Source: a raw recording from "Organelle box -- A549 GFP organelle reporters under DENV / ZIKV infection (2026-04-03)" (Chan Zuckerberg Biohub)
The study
Live A549 human lung adenocarcinoma cells, each well carrying one GFP-tagged organelle marker, were imaged in 3D every 6 h on a spinning-disk confocal. Conditions were two uninfected replicate wells, Dengue virus and Zika virus. Filming began a few hours after virus was added to the infected wells; no dose is given.

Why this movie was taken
It is one of 17 uninfected control fields with this marker (wells A4 and B4), here well B4, for comparison with Dengue (C4) and Zika (D4) fields. Nobody chose it for what it shows. Left panel: GFP-tagged RPL36, a ribosome marker, as the archive's maximum projection, which may not span the cells' whole depth; gamma 0.7, fixed contrast, bright parts can saturate. Right panel: label-free phase of the same field, one plane. Scale 0.352 µm per pixel. Only 4 frames, at 0, 6, 12 and 18 h after the first, so cells can move, divide or detach unseen between frames. No correction for bleaching, drift or focus. Fields of one well may overlap and are not independent replicates.

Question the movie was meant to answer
In uninfected cells, where is the RPL36 signal, and do its distribution or brightness, or the cells' number, shape and arrangement, change over 18 h?

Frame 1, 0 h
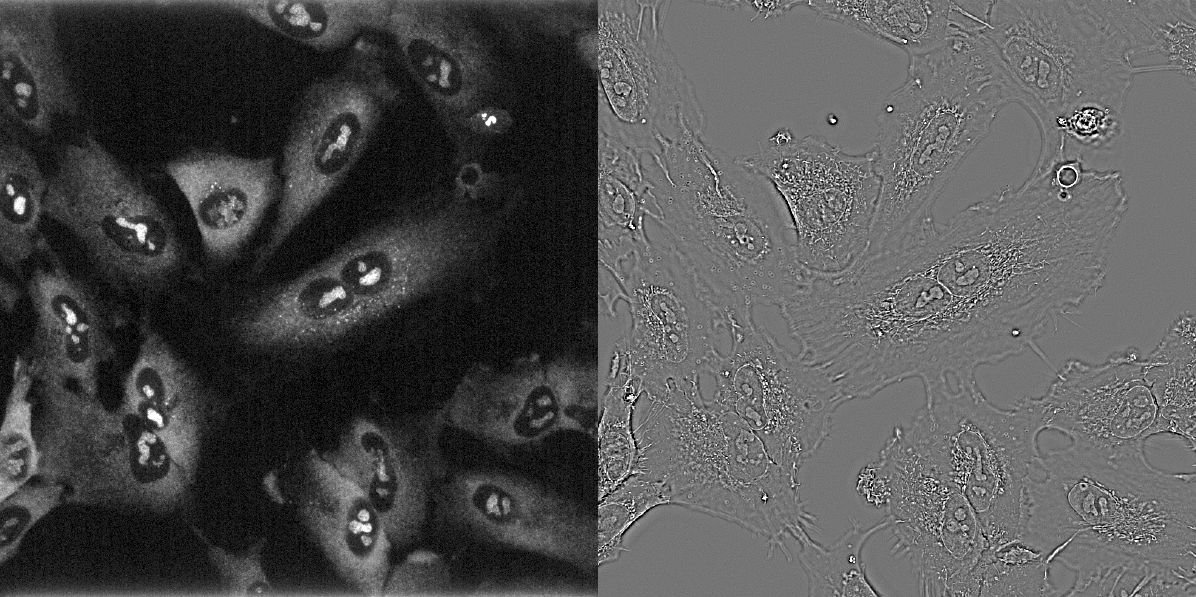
A549 cells make RPL36, a protein of the large (60S) ribosomal subunit, in the cytoplasm. From other work, ribosomal proteins like it are imported into the nucleus, assemble with new rRNA in the nucleolus, and leave in subunits that mature and translate in the cytoplasm. The GFP tag therefore reports two pools, the nucleolar assembly site and cytoplasmic ribosomes, though it cannot separate assembled from free protein. These uninfected cells give the baseline against which Dengue and Zika, which depend on host ribosomes, will be compared.

Most cells show both pools: RPL36 is concentrated in one or several lobed nucleoli, sparse in the surrounding nucleoplasm, and spread through the cytoplasm, strongest near the nucleus and fading into the lamellae, which phase shows are broad and probably too thin to hold much signal. This fits ongoing ribosome production, but one frame cannot measure its rate. Cells differ: a compact cell above the centre and one at the left edge have brighter cytoplasm but dimmer, ragged nucleoli, perhaps reflecting expression level, cell-cycle stage or nucleolar activity. The large central cell appears to hold two nuclei.

The cells are spread, adherent and subconfluent, with open substrate for movement or growth. None is clearly in mitosis; a few small rounded bodies are probably dead cells or fragments.

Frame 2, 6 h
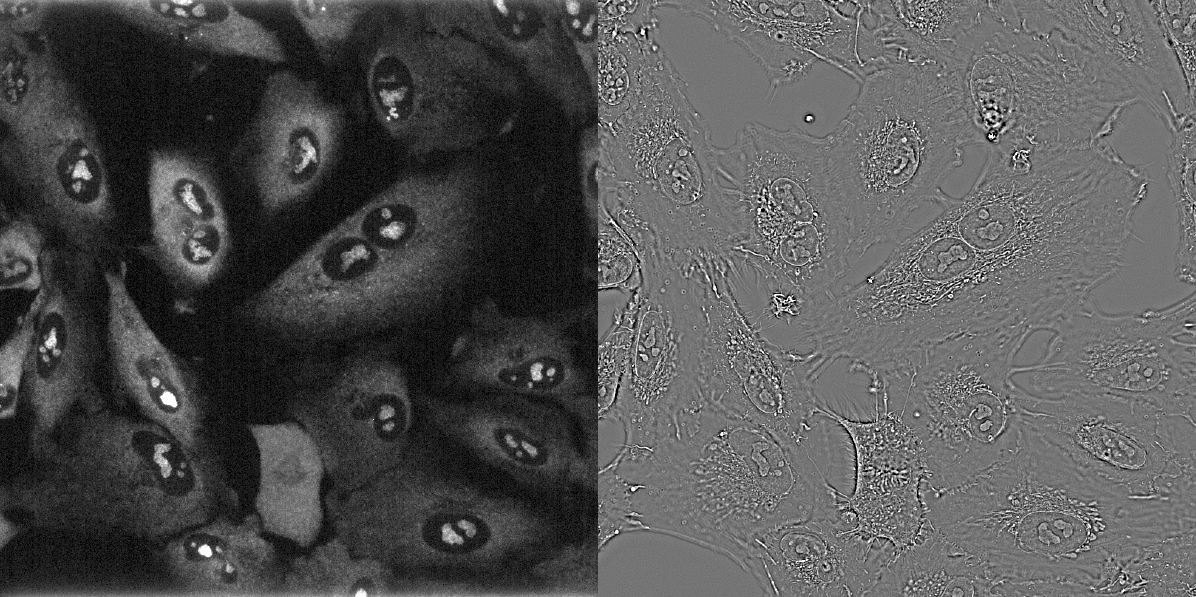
Some of these uninfected cells are very probably cycling while most keep making ribosomes. A compact cell at the lower middle has lost its distinct nucleoli: RPL36 is almost even through it, about a quarter dimmer in a central patch where phase shows short, aligned rods, probably condensed chromosomes. The cell has also contracted on spiky, probably retraction, fibres. This fits mitosis before anaphase, when nucleoli disassemble, most nucleolar proteins leak into the cytoplasm (PMC7397901) and chromosomes exclude ribosomes, though no DNA marker confirms it.

Where the compact bright cell with ragged nucleoli stood, a bright cell now holds two nuclei with better-defined nucleoli. If it is the same cell, its nucleus probably divided unseen; no boundary shows between the two, so cytokinesis may be incomplete or failed. That favours the cell-cycle explanation of the ragged nucleoli, without proving it.

Elsewhere the two-pool pattern persists. Two overlapping left-hand cells have separated, one becoming spindle-shaped, yet their nucleolar arrangements remain recognisable, so nucleoli held together during migration. The large binucleate cell still has two nuclei. The field now holds about 26 nuclei against about 20, and open substrate has roughly halved, through division, immigration and spreading that these frames cannot separate.

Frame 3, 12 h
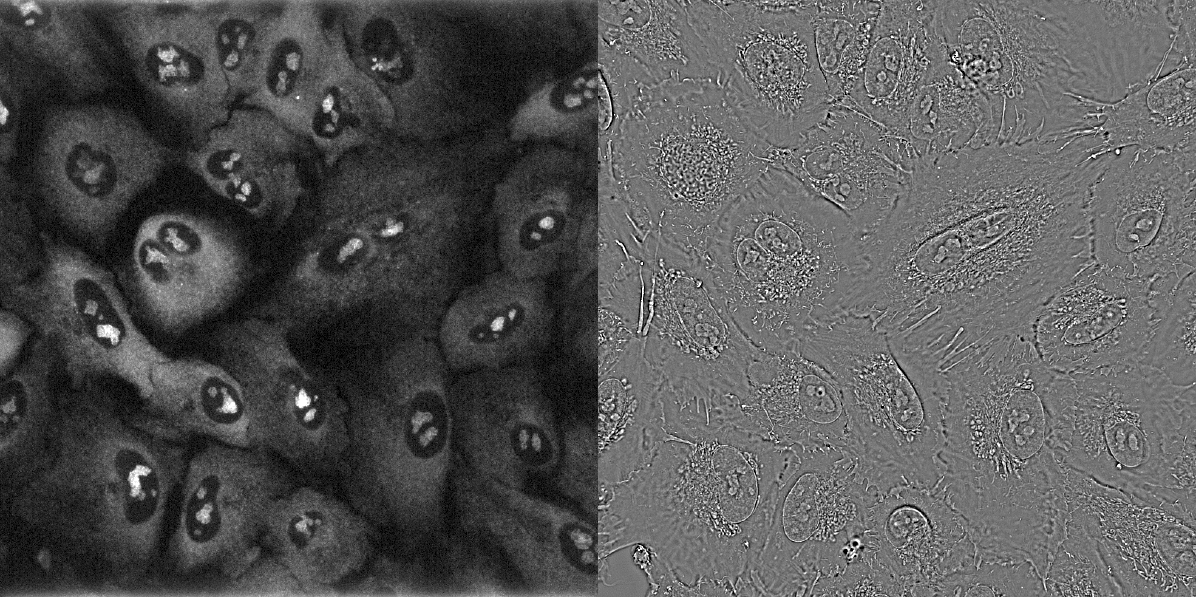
These uninfected cells have spread and come together, closing almost all the open substrate. Nuclei number about 27, little different from about 26 at 6 h, so the gaps closed mainly through spreading and rearrangement rather than many added cells. The contracted, probably mitotic cell is gone, and every nucleus in its area has distinct nucleoli. Two neighbouring cells there could be its daughters: other work shows nucleoli re-form soon after mitosis, so 6 h is ample. They cannot be traced, and detachment is not excluded.

The bright cell with two nuclei still shares one smooth cytoplasm without a boundary after 6 h, which favours failed cytokinesis over a late division; both nuclei keep nucleolar RPL36. The large binucleate cell also persists, though its nuclei contrast less with the cytoplasm. Phase still shows the pair, now inside a narrower, ridged outline, so a change in nuclear shape probably contributes, with or without a focus shift. Above the bright cell, two close nuclear lobes may be recent sisters, a further binucleate cell or one lobed nucleus.

RPL36 still occupies nucleoli and cytoplasm, so crowding has not visibly redirected it. One upper-left cell has dim nucleoli, but phase does not resolve its nucleus, so depth may explain this.

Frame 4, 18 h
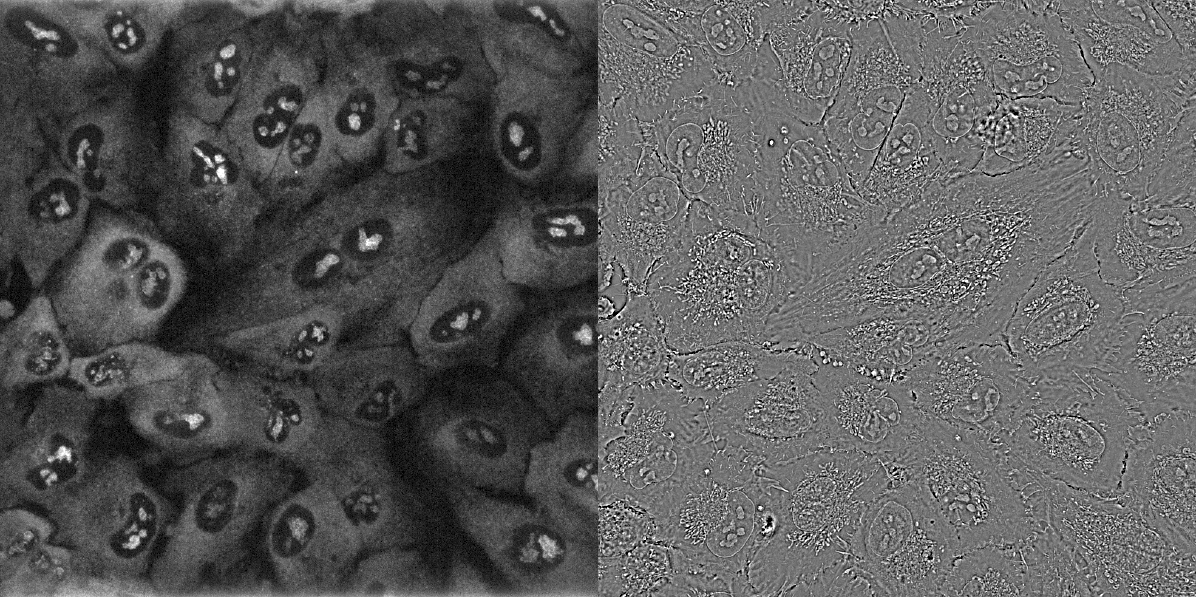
The A549 cells have packed into an almost continuous sheet with about 36 nuclei, up from about 27 at 12 h, so division, immigration or both continued. No cell is caught in mitosis, but beside the bright binucleate cell, two small neighbours with relatively bright cytoplasm have RPL36 in many small nucleolar pieces. They are probably recent sisters. In other cells, nucleolar size and number change through the cycle as nucleoli fuse (PMC7397901), which would explain the fragments. Their parent is uncertain: the elongated cell there at 12 h is one candidate, but a cell just below them has its pattern of one large and one dim nucleolus, and a similarly bright cell lay at the left edge at 12 h. A second pair of bright neighbours, with dim, broken nucleoli, has appeared in the lower-left corner.

The bright cell still has two nuclei in one undivided cytoplasm, strengthening the case for stable binucleation, though its origin remains unseen. The large binucleate cell's nuclei stand out again, so their 12 h fading was temporary, consistent with nuclear shape or focus rather than lasting RPL36 redistribution.

The brightest nucleoli are somewhat dimmer than at 12 h, but cytoplasmic RPL36 is steady and the two-pool pattern holds. Over 18 h, the uninfected baseline is crowding and probable proliferation, without a clear field-wide shift in RPL36.

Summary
RPL36 enters the 60S ribosomal subunit in the nucleolus and works in cytoplasmic ribosomes. Its two visible pools therefore mark where subunits are assembled and where they are used, though GFP cannot separate assembled from free protein or measure production rate.

At 0 h the A549 cells were spread and subconfluent, with RPL36 in lobed nucleoli, sparse in the nucleoplasm and strongest in the cytoplasm near the nucleus. At 6 h one contracted cell had lost its nucleoli and carried nearly even RPL36 around a dimmer patch of rod-like bodies, probably mitotic chromosomes. By 12 h it was gone, and nearby nuclei had distinct nucleoli, perhaps those of its daughters. By 18 h the cells formed an almost continuous sheet, and two probable sisters next to the bright binucleate cell, of uncertain parent, had fragmented nucleoli.

Thus cells appear to dismantle and rebuild nucleoli as they cycle, while the population keeps both pools. The large binucleate cell persisted throughout, and its 12 h fading was temporary.

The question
RPL36 lies in nucleoli and cytoplasm in all four frames. Individual cells vary and the probable mitotic cell at 6 h departs from the pattern, but no lasting field-wide redistribution is visible. Cytoplasmic brightness stays steady; the brightest nucleoli are somewhat dimmer at 18 h, but this is not a robust change, and three other uninfected fields show no consistent trend. Visible nuclei number about 20, 26, 27 and 36 at 0, 6, 12 and 18 h. Cells move, become more closely packed and close almost all the open substrate by 12 h; the other three uninfected fields fill in similarly.

The movie answers distribution and arrangement clearly, but brightness and number only partly. Bleaching, focus and saturation are uncorrected, and division cannot be separated from immigration or field shift. Without infected fields, it cannot show what infection changes.

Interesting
1. *Stable binucleation.* The large cell keeps two nuclei from 0 to 18 h, and the bright cell from 6 to 18 h, all with nucleolar RPL36. Failed cytokinesis is likely, fusion possible. Persistence is fairly certain, origin is not. Film every 5–10 min with membrane and DNA markers, and measure DNA content.

2. *Nucleolar state and cytoplasmic RPL36.* The compact cell at 0 h and the small pair at 18 h combine relatively bright cytoplasm with ragged or fragmented nucleoli. Another uninfected well also shows a pair with finely fragmented nucleoli at 18 h, near where a contracted cell without distinct nucleoli lay at 12 h. This favours the cell cycle, but tag expression or nucleolar stress could contribute; confidence is moderate for the pattern, low for the cause. Combine tracking with a cell-cycle reporter, nascent-rRNA labelling and endogenous RPL36 staining.

3. *Possible engulfment.* A phase-dense body with RPL36-bright granules lies near an upper-right cell at 0 h; similar dense material and bright granules sit against a nucleus there at 6, 12 and 18 h. Between 6 and 12 h the granules and that nucleus both moved about 16 µm, so the material was probably carried by the cell. Airway epithelial cells can ingest apoptotic cells (PMC7448217), but debris could be stuck on top. Confidence is low to moderate. Test with z-stacks, a lysosome marker and pH-sensitive labelled apoptotic cells.

